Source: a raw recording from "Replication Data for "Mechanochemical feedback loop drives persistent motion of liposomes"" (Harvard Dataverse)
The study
A cell-free system. Purified E. coli MinD, an ATPase that binds membranes with ATP, and MinE, which stimulates its ATP hydrolysis and release, are combined with cell-sized liposomes on a negatively charged supported lipid bilayer and imaged by confocal microscopy. The paper's defaults are 2.5 µM MinD (20% mCherry), 5 µM MinE-His (20% Atto488), 2.5 mM Mg-ATP, and Atto655-PE in both bilayer and liposomes; whether all apply here is not stated.

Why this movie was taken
It is one of a set varying buffer salts, lipid phase separation and MinE tag position. Here the buffer has 5 mM MgCl2 and 150 mM KCl, with MinE-His. Panels: top left MinE (green), top right MinD (magenta), bottom left lipid (red), bottom right merge; identities are inferred. Seen from above; plane or projection unknown. 156 frames, about 100 s apart on average (first few about 70 s), 0 to about 257 min, from stamps taken to be seconds ("EGFP" is the 488 nm channel). Scale bar 5 µm; about 0.080 µm/pixel after 4x enlargement. Time of protein addition is unknown. The small, noisy field limits detail; gamma 0.85.

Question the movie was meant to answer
In this buffer, how are MinD and MinE distributed on the liposome and bilayer over time, and does the liposome's position or shape change?

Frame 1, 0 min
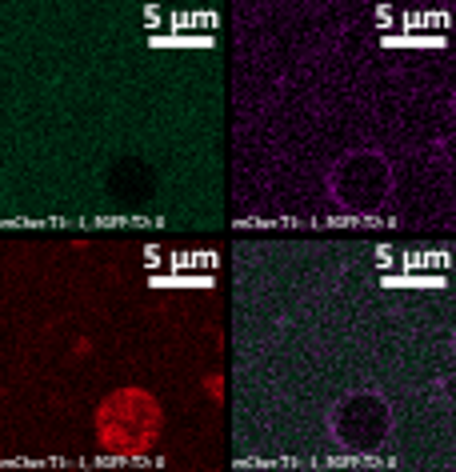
The system is a minimal version of the E. coli division-site machinery, placed outside a cell-sized liposome that rests on a supported bilayer. In other work, MinD dimerises when it binds ATP and inserts its amphipathic helices into negatively charged membrane, where it recruits more MinD as well as MinE. MinE then triggers ATP hydrolysis and releases MinD, which must exchange its nucleotide before it can rebind. This cycle can build waves or oscillations on membranes. In a related assay, this much KCl and MgCl2 favours adhesion between negatively charged membranes (PMC7986748), so the liposome should stick to the bilayer. The experiment asks whether the proteins become unevenly distributed between liposome and bilayer, and whether that moves or deforms the liposome.

At the start, MinD is already bound at the liposome, forming a thin, faint and slightly uneven rim around a protein-free zone. MinE shows no clear rim and is spread through the surroundings but excluded from that zone, so the proteins act from outside. The liposome is round and about 5.5 µm across in this plane. Its lipid signal fills the disc instead of outlining it, which suggests a section near its base, so the protein-free zone is probably the tight contact with the bilayer as much as the lumen. Neither protein shows an evident wave on the surrounding bilayer, though noise could hide a weak one. One frame cannot tell whether MinD binding is steady or cycling.

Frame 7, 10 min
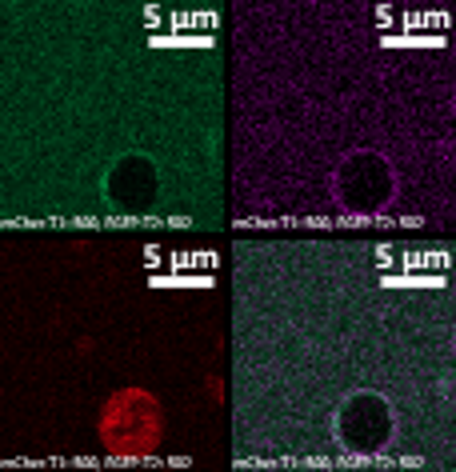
MinE is now joining MinD on the liposome, starting on one side. For the first 3 min MinE stays in solution while MinD already lines the membrane. At about 5 min a small MinE patch appears on the left flank, where the MinD rim looked slightly stronger at the start, and by 8–10 min it has spread into an arc over the left and top. A fainter MinE signal also appears near the neighbouring lipid object at the right edge. Since MinD recruits MinE to membrane, MinE was probably still mixing in or needed enough local MinD to bind; the rising MinE background fits mixing, but does not prove it.

MinD stays around the rim without a clear loss where MinE arrives, so MinE-driven release is not yet evident. The MinE-rich side could be an early polarity or a slow front; sampling about every 100 s would miss faster cycling. The bilayer still shows no wave. Its lipid signal falls to about half while the liposome's barely changes; bleaching should dim both, so the focus has probably risen slightly off the bilayer, which could also raise the MinE background. The liposome stays round, with at most a few tenths of a micrometre of displacement, too little to call movement.

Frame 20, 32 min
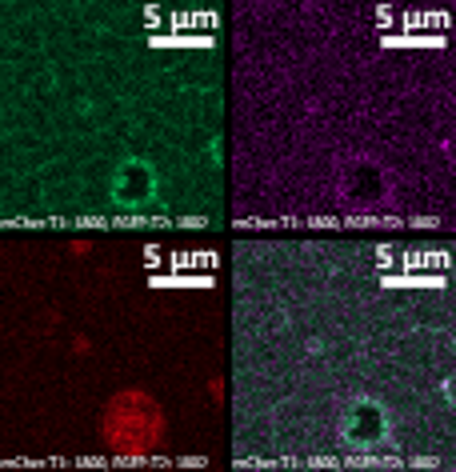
MinE now encircles the liposome, and the protein-free zone is closing inward with both proteins at its edge. MinE stays strongest on the left flank until about 20 min, then forms a brighter, clumpy ring by 25 min. The dark core shrinks from nearly 4 to about 2 µm, fastest after 20 min, and from 28 min a MinE lobe pushes in from the left. The lipid disc narrows only slightly, from about 5.5 to 5.1 µm, so the liposome has not shrunk in step. The dark area is therefore probably a tight contact with the bilayer that proteins are entering from its edge; focus drift or inward membrane folding could also explain this.

MinD's rim broadens and shifts inward by about 0.4 µm, trailing just outside the MinE ring. Its peak contrast drops by roughly a fifth, but the MinD summed over the rim hardly changes, so the frames show redistribution and not the net loss expected if MinE were clearing it. Continued rebinding may balance release. Meanwhile the MinD signal over the open bilayer rises by about half, although the lipid signal there is no higher than at the start, so MinD is probably loading onto the bilayer too. Faint MinE strands appear on the bilayer, suggesting a weak network rather than a travelling wave. The neighbouring object gains MinE and a MinD spot. The liposome barely shifts.

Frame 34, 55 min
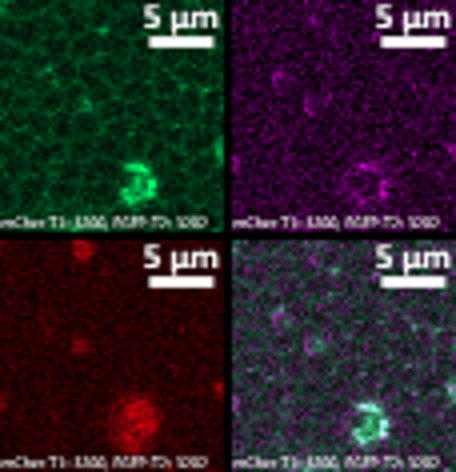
MinD and MinE together fill most of what remained of the liposome's protein-free core. The MinE lobe grows inward from the left, divides the core by about 43–46 min, and leaves only small dark gaps by 55 min. MinD moves in with it: its rim contracts from about 2.1 to 1.5 µm in radius and sharpens into a broken ring, with contrast rising by more than half, overlapping MinE most strongly at the top and right. MinE therefore does not clear MinD from the contact; continued ATP-dependent rebinding is plausible, though focus drift could contribute to the sharpening.

The lipid disc narrows to about 4.3 µm, with a bright core about 3 µm wide, closer to the MinE zone's width, inside a fainter halo. The contact patch may therefore be contracting or the lower membrane remodelling, though a change of focal plane would look similar. The MinE zone's left edge retreats while its right edge holds, so its small shift in centre is not clear movement.

On the bilayer, MinE's strands now form a clearer, nearly stationary mesh. In other work MinDE also forms quasi-stationary meshes in which the proteins keep exchanging (PMC6803595). MinD over the bilayer is now nearly double its starting level at a similar lipid signal, and is slightly richer along the MinE strands. It also gathers at two small sites, at least one on a lipid object.

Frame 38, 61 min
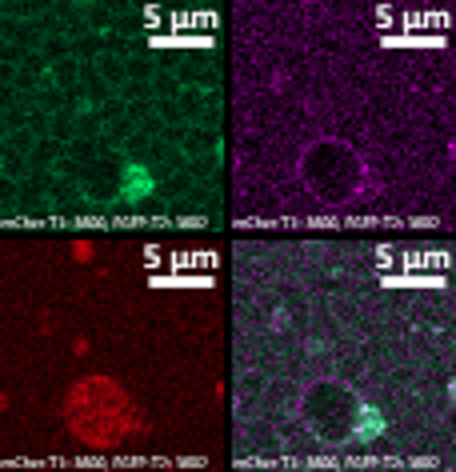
The liposome is now moving, leaving its MinE-rich former contact site behind. Its lipid body shifts about 3 µm left, fastest before 58 min and more slowly by 61 min, while neighbouring lipid objects stay put, ruling out field drift. The MinE patch barely moves and its last gaps fill, so this MinE sits mainly on the bilayer or on lipid left at the old site, not on the liposome's travelling membrane. A thin lipid tail toward the patch suggests a remaining attachment.

From 56 min a fresh protein-free zone opens on the left and grows to about 5 µm across its MinD rim, while the lipid disc widens again from about 4.3 to nearly 6 µm. This fits the liposome slipping off a contracted contact and spreading onto clean bilayer. MinD is strongest where liposome and patch meet.

Probably MinDE filling the old contact weakened adhesion there, and stronger adhesion on bare bilayer pulled the liposome away. Random release or local flow could also have triggered the move.

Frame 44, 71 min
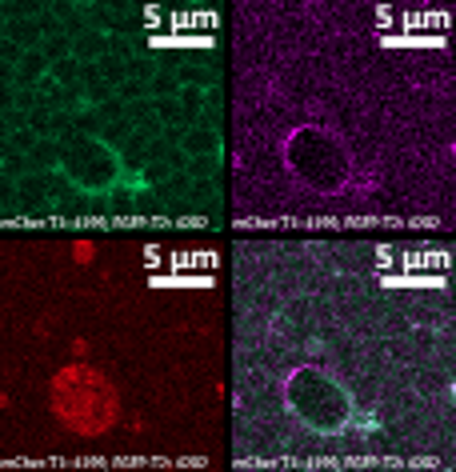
The liposome is now polarised along its direction of travel, with MinE behind and MinD in front. It creeps about 1.5 µm further, up and to the left, more slowly than in the first jump. MinE extends from the old patch along both flanks as a crescent at the rear, while the patch shrinks to a small remnant. MinD surrounds the contact zone throughout, but its clear front peak appears only by 70–71 min, so that peak probably did not start the movement.

MinE's release of MinD at the rear, with rebinding at the front, could build this pattern. Probably adhesion is weaker where MinE is enriched, so the contact peels behind and spreads ahead, and each step renews the asymmetry. Correlation alone cannot prove that feedback, and release of tension in the tether could also contribute.

The lipid tail thins to a small deposit at the old site, though MinE still bridges to it. The protein-free zone stretches into an oval along the path, and the lipid body lengthens with it, to about 6.2 by 5.0 µm, so the lower part of the liposome deforms and not only the protein pattern at its contact.

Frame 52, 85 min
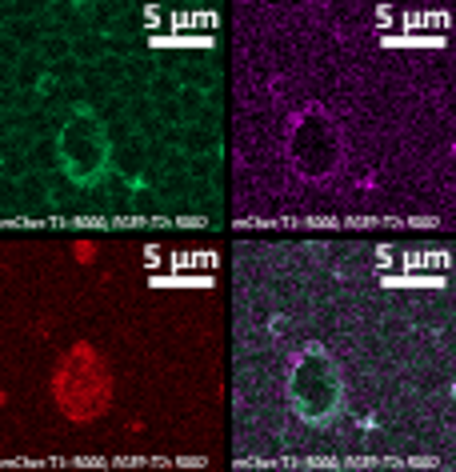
The liposome is losing its front–rear polarity as MinE spreads from the rear around both flanks toward the leading edge. It creeps only about 1 µm further, now mostly upward, and has nearly stopped by 83–85 min. MinD's front peak is strongest around 78–82 min, then shrinks toward a small patch at the upper left as MinE approaches a complete ring; at 85 min it is down by about a quarter but still the brightest part of the rim. This fits MinE-driven MinD release beginning to reach the front, and weakens my suggestion that each step renews the asymmetry.

The liposome's leading edge also meets a nearly stationary small lipid object coated with both proteins, making the combined lipid outline egg-shaped. Contact could guide or block its movement; fusion cannot be resolved.

The protein-free contact narrows, and MinE begins entering from the lower left, recalling the stage before the first jump. Behind, the MinE bridge to the old site thins and is essentially gone by 85 min, leaving a remnant with MinE and renewed MinD, so release of the tether brought no visible new jump.

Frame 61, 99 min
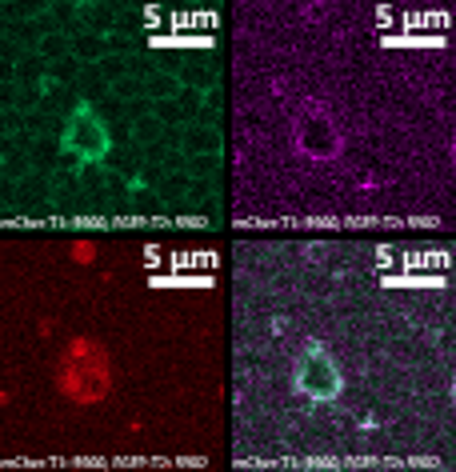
The liposome is losing its contact with the bilayer, mainly by peeling at the rear while its front stays pinned. MinE now forms a nearly closed ring, and its rear edge retracts almost 2 µm toward the small lipid object at the front, which barely moves. The protein-free zone shrinks from an oval about 4 µm long to a triangle about 2 µm across. From 93 min short MinE strands trail behind the retreating edge, probably protein left on bilayer the liposome has vacated.

The lipid body's rear also retracts, by about 1.5 µm, while lipid signal from the bilayer holds steady, so a focus change is unlikely to explain it. Its centre shifts slightly forward, but no second jump occurs. This resembles the closing contact before the first jump and fits weaker adhesion where MinE accumulates; the front object may be holding the liposome back.

MinD's front patch disappears after 90 min. By 99 min MinD is clearest along the rear, overlapping MinE, so the earlier front–rear separation is gone, though noise makes a true reversal uncertain.

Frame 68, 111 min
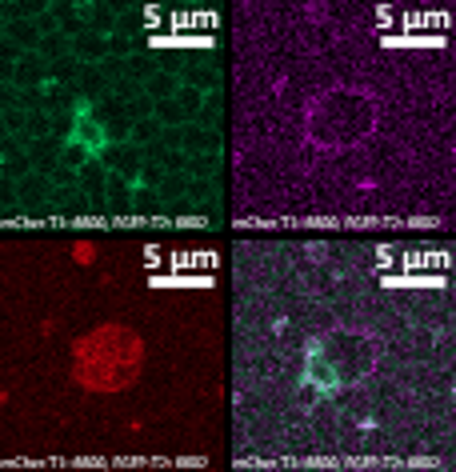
The liposome makes a second jump, again after MinE has closed in on its old contact site. Until 108 min it hardly moves while the MinE ring tightens, its protein-free core shrinks and the lipid disc narrows to about 4.7 µm. Between 108 and 111 min the lipid body shifts about 2 µm to the right and slightly up, while neighbouring objects stay put. The small object that lay at its front does not move either, but the lipid body still touches it, so it is now at the trailing side and probably acts as a tether. MinE stays behind as a compact patch with only a small gap, now under the liposome's left edge.

A MinD-lined contact spreads as it moves: a thin arc bulges out on the right at 109 min, and by 111 min a faint ring about 5 µm wide matches the lipid disc, which has rounded up and broadened, with little MinE inside.

The repeat strengthens the idea that MinDE invading the contact weakens adhesion until the liposome slips onto fresher bilayer. No MinD front peak is evident beforehand, and the direction departs from the earlier path, so stored polarity probably did not steer it. Local flow or random detachment remains possible.

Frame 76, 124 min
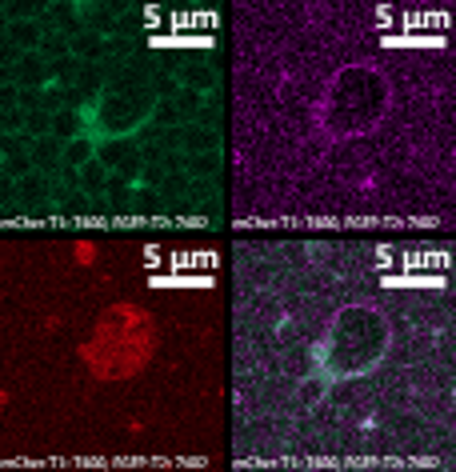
The liposome has repolarised and is creeping on after its second jump, up and to the right, with MinE behind and MinD alone along the leading edge. The MinD-lined contact advances nearly 2 µm, gradually rather than in another leap, and becomes a slightly elongated oval. From 113 min MinE grows out of the old patch as a thin arc, which by 124 min follows the trailing flank around to the right side; a shorter strand marks the left flank.

This repeats the crescent seen after the first jump. Again it forms once movement is under way, so displacement beside a MinE-rich site probably creates the polarity, which may then bias peeling toward the rear. MinD persists where MinE arrives and has no clear front peak, so release at the rear is partial or quickly offset by rebinding.

The old patch closes its gap. The blunt lipid bulge beside it is the small lipid object the liposome ran into before this jump, still joined to it and coated with both proteins. This object, fixed until now, is drawn about 0.4 µm after the liposome while a more distant lipid deposit stays still, so the link is probably under tension. That tether could slow the creep, while its pull could help deform the contact.

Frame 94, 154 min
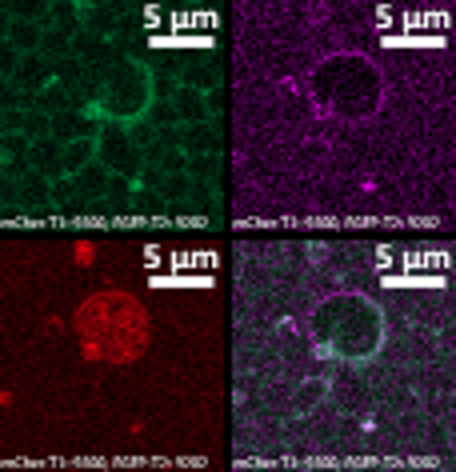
The liposome turns while keeping its polarity, now creeping up and to the left, away from its MinE crescent. It shifts about 1.4 µm in 30 min, far slower than a jump, at a steady pace of roughly 0.04–0.06 µm per minute that continues to the end of the interval; it heads upward at first and bends left after about 130 min. MinE already lines the lower right flank at 124 min, then climbs the right side as that edge retracts, while MinD alone marks the upper left edge, which advances steadily. MinD also remains along the MinE-coated edge.

Because the crescent precedes the turn, this supports MinE-rich membrane biasing where the contact peels, although relaxation around a tether could also steer it. The old MinE patch ends at the contact's lower left edge, on the small lipid object that the liposome met before its second jump. That object is drawn only another 0.4 µm or so, so it probably remains an attachment. The lipid bulge is absorbed and the contact rounds up, so tension has probably eased. MinE strands remain on the bilayer behind.

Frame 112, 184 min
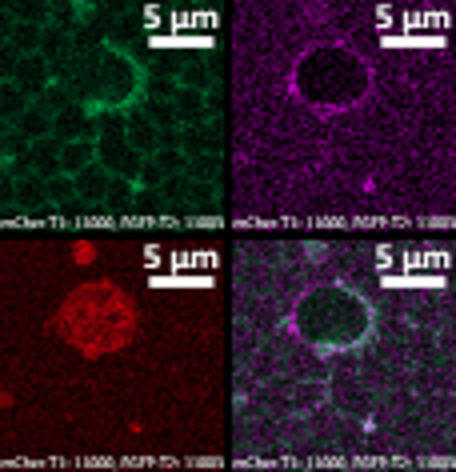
The liposome keeps creeping up and to the left with its polarity intact, in the direction set by its MinE crescent. It covers about 1.4 µm in 30 min without a jump. The MinD-only edge advances early, while the MinE-coated right edge retracts throughout and faster after about 169 min; the left side meanwhile reaches a neighbouring object, and the contact becomes a slight oval. MinD remains on both edges, so the polarity still lies mainly in MinE. Biased peeling behind and spreading ahead again fits, though correlation alone cannot prove it.

The advancing edge now meets two nearly stationary small lipid objects, one above by about 169 min and one at the left by about 170–177 min. The left one is a separate protein-coated object that has lain near this spot since the start. The contact turns angular at 174 min, with corners near them, suggesting local pinning. MinD becomes brightest at the left junction, which may simply be protein already on that object. The object met before the second jump, still carrying the old MinE patch, marks the contact's lower edge as a small lipid bump and remains attached. MinE's bilayer mesh stays nearly fixed and looks more evenly polygonal.

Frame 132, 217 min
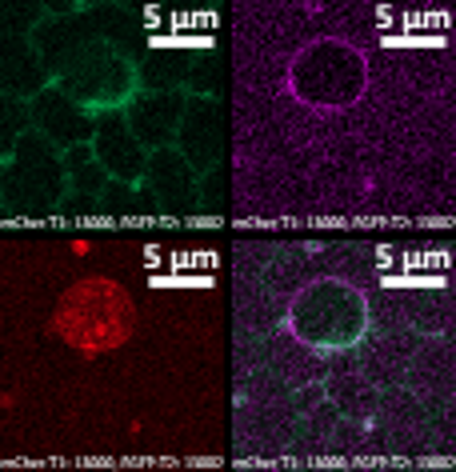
The MinE network on the bilayer coarsens abruptly just as the liposome has almost stalled with its polarity intact. Between about 184 and 191 min the number of mesh cells falls by nearly half, as small cells give way to fewer, larger polygons, and then it hardly changes. Over the same minutes MinE over the bilayer falls by about a quarter and MinD by nearly a tenth, while the lipid signal holds, so this is a change in the proteins and not in focus. Protein probably leaves weaker strands, and some leaves the membrane. The speed suggests a threshold in conditions, such as ATP, ADP or free protein, but the frames do not show which. The deposit at the first abandoned site and the strands ending there stay put, perhaps anchoring the network.

The contact moves only about 0.4 µm up and to the left, and rounds up slightly. MinE's crescent fades from the upper right and concentrates along the bottom and lower right, while MinD becomes a sharper, more even ring that includes the MinE-coated edge. Because MinE asymmetry persists with so little movement, polarity alone does not set the speed. The liposome had already slowed against the object at its left edge, so that object and the lasting attachment below probably hold it; declining ATP could also slow it.

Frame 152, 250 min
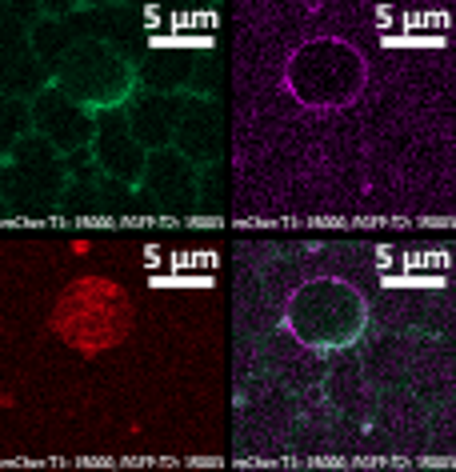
The system has settled into a nearly stationary state: the liposome stays polarised but moves no more than about 0.2–0.3 µm, mostly to the left, close to the measurement limit. MinE keeps its crescent along the bottom and lower right, while MinD forms a ring around the whole contact, including the MinE-coated edge. MinD's brightest spots flicker around the ring, most often at the left junction, so they show no new front.

This MinD ring weakens my suggestion that declining ATP caused the stall, because MinD should leave the membrane once ATP runs out, although slower cycling remains possible. The contact holds only a faint, steady MinE haze, without the inward invasion that preceded both jumps. Adhesion has therefore probably not weakened enough for a third, and the left object and lower attachment still pin the liposome.

On the bilayer, MinE's large polygons keep their main strands and junctions, so coarsening has nearly stopped. The strands and crescent keep their brightness, so there is no sign of further MinE loss.

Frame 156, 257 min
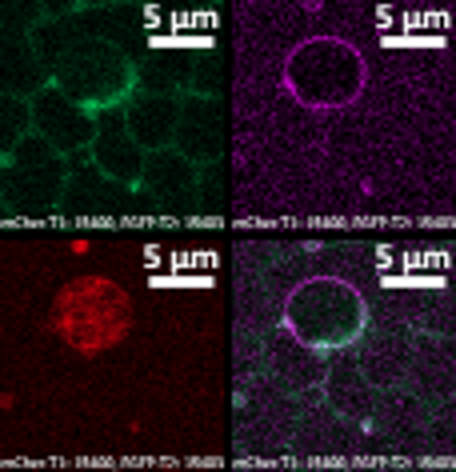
The system holds its nearly stationary state to the end of the movie: the liposome stays polarised and attached without measurable movement, since the tiny shift of its contact is no larger than the jitter of neighbouring lipid objects. MinE keeps its crescent along the bottom and lower right, while MinD rings the whole contact and still flickers brightest near the left junction. MinE does not invade the contact, so nothing resembles the run-up to a third jump.

On the bilayer, MinE's polygons keep their main strands, junctions and brightness, so the pattern is maintained without visible MinE loss.

Over the whole movie, both jumps followed MinE and MinD filling a shrinking contact, and the slower creep mostly led away from a MinE-rich rear. MinDE therefore probably moves the liposome by locally weakening adhesion, with tethers and small lipid objects limiting it. One liposome without a protein-free or ATP-free control cannot prove this.

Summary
MinD binds membrane with ATP and recruits MinE, which triggers its release (known from other work). Here that cycle seems to control how a liposome adheres to the bilayer. MinD rims the liposome at 0 min. MinE arrives from about 5 min and encircles the contact by 25 min; both proteins then close inward and fill it by 55–61 min, while MinD also builds up over the bilayer. The contact narrows, and the liposome jumps about 3 µm around 56–61 min, leaving a MinE patch and a thin lipid tail behind. It creeps with MinE behind until it meets a small fixed lipid object and MinE closes around the new contact (85–108 min), then jumps about 2 µm at 108–111 min, still joined to that object. A MinE crescent reforms behind it, and it creeps mainly up and left until about 184 min, then almost stalls beside a second object. It ends about 9 µm from its start. At 184–191 min MinE's mesh on the bilayer abruptly coarsens into large polygons. Probably MinDE weakens adhesion locally, so the liposome peels where the proteins accumulate and spreads onto clean bilayer.

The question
The movie answers the descriptive question clearly for this one liposome, but only partly explains it. MinD mostly rims the contact (0, 61, 257 min), entering it with MinE before each jump. MinE changes from solution (0 min) to a patch at the abandoned site (61 min), a near-closed ring (99 min) and a rear crescent (184 and 257 min), with a mesh on the bilayer. Position clearly changes, while distant lipid objects stay put. Shape changes in both contact and lipid disc: the disc narrows from 5.5 to 4.3 µm before the first jump, re-spreads to about 6 µm as an oval along the path, and repeats this around the second. It ends nearly round and about 6.2 µm wide, which could be spreading or focus. Fast cycling, the liposome's height and cause remain unresolved without protein-free or ATP-free controls.

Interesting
1. Both jumps followed MinDE invading a shrinking contact (55–61 and 99–111 min). A second liposome recorded in the same buffer does the same twice, at about 35–42 and 68–76 min. Its different times argue against shared flow. Later, MinE alone fills much of that liposome's contact for over 100 min without a jump, so MinE there is not enough; MinD entry and loss of contact area may also be needed. Fairly sure of the sequence, less of the cause. Interference imaging of the membrane gap, with ATP-free and MinE-free controls, would test it.

2. MinE forms a crescent behind the liposome, while MinD also remains on that edge (184, 257 min). After each jump the crescent forms once movement is under way, yet it precedes the turn at 124–154 min, so motion may create a polarity that later steers it. The object left at the trailing side by the second jump is dragged a little and stays attached to the end, so tethering could also steer. Moderately sure of the pattern, unsure of feedback. Holding or displacing a liposome with a micropipette would show which comes first.

3. MinE's mesh loses nearly half its cells within about 7 min (184–191 min) as MinE over the bilayer drops by a quarter; the second liposome's bilayer also coarsens then, so the cause is shared, perhaps a threshold in ATP, ADP or free protein. Several strands end at stationary lipid deposits, including the first abandoned site (184, 257 min), which may pin the network. Sure of the abrupt coarsening, unsure of its cause and of pinning. Adding fresh ATP or protein at that point, photobleaching recovery, and bilayers seeded with lipid particles would test these.

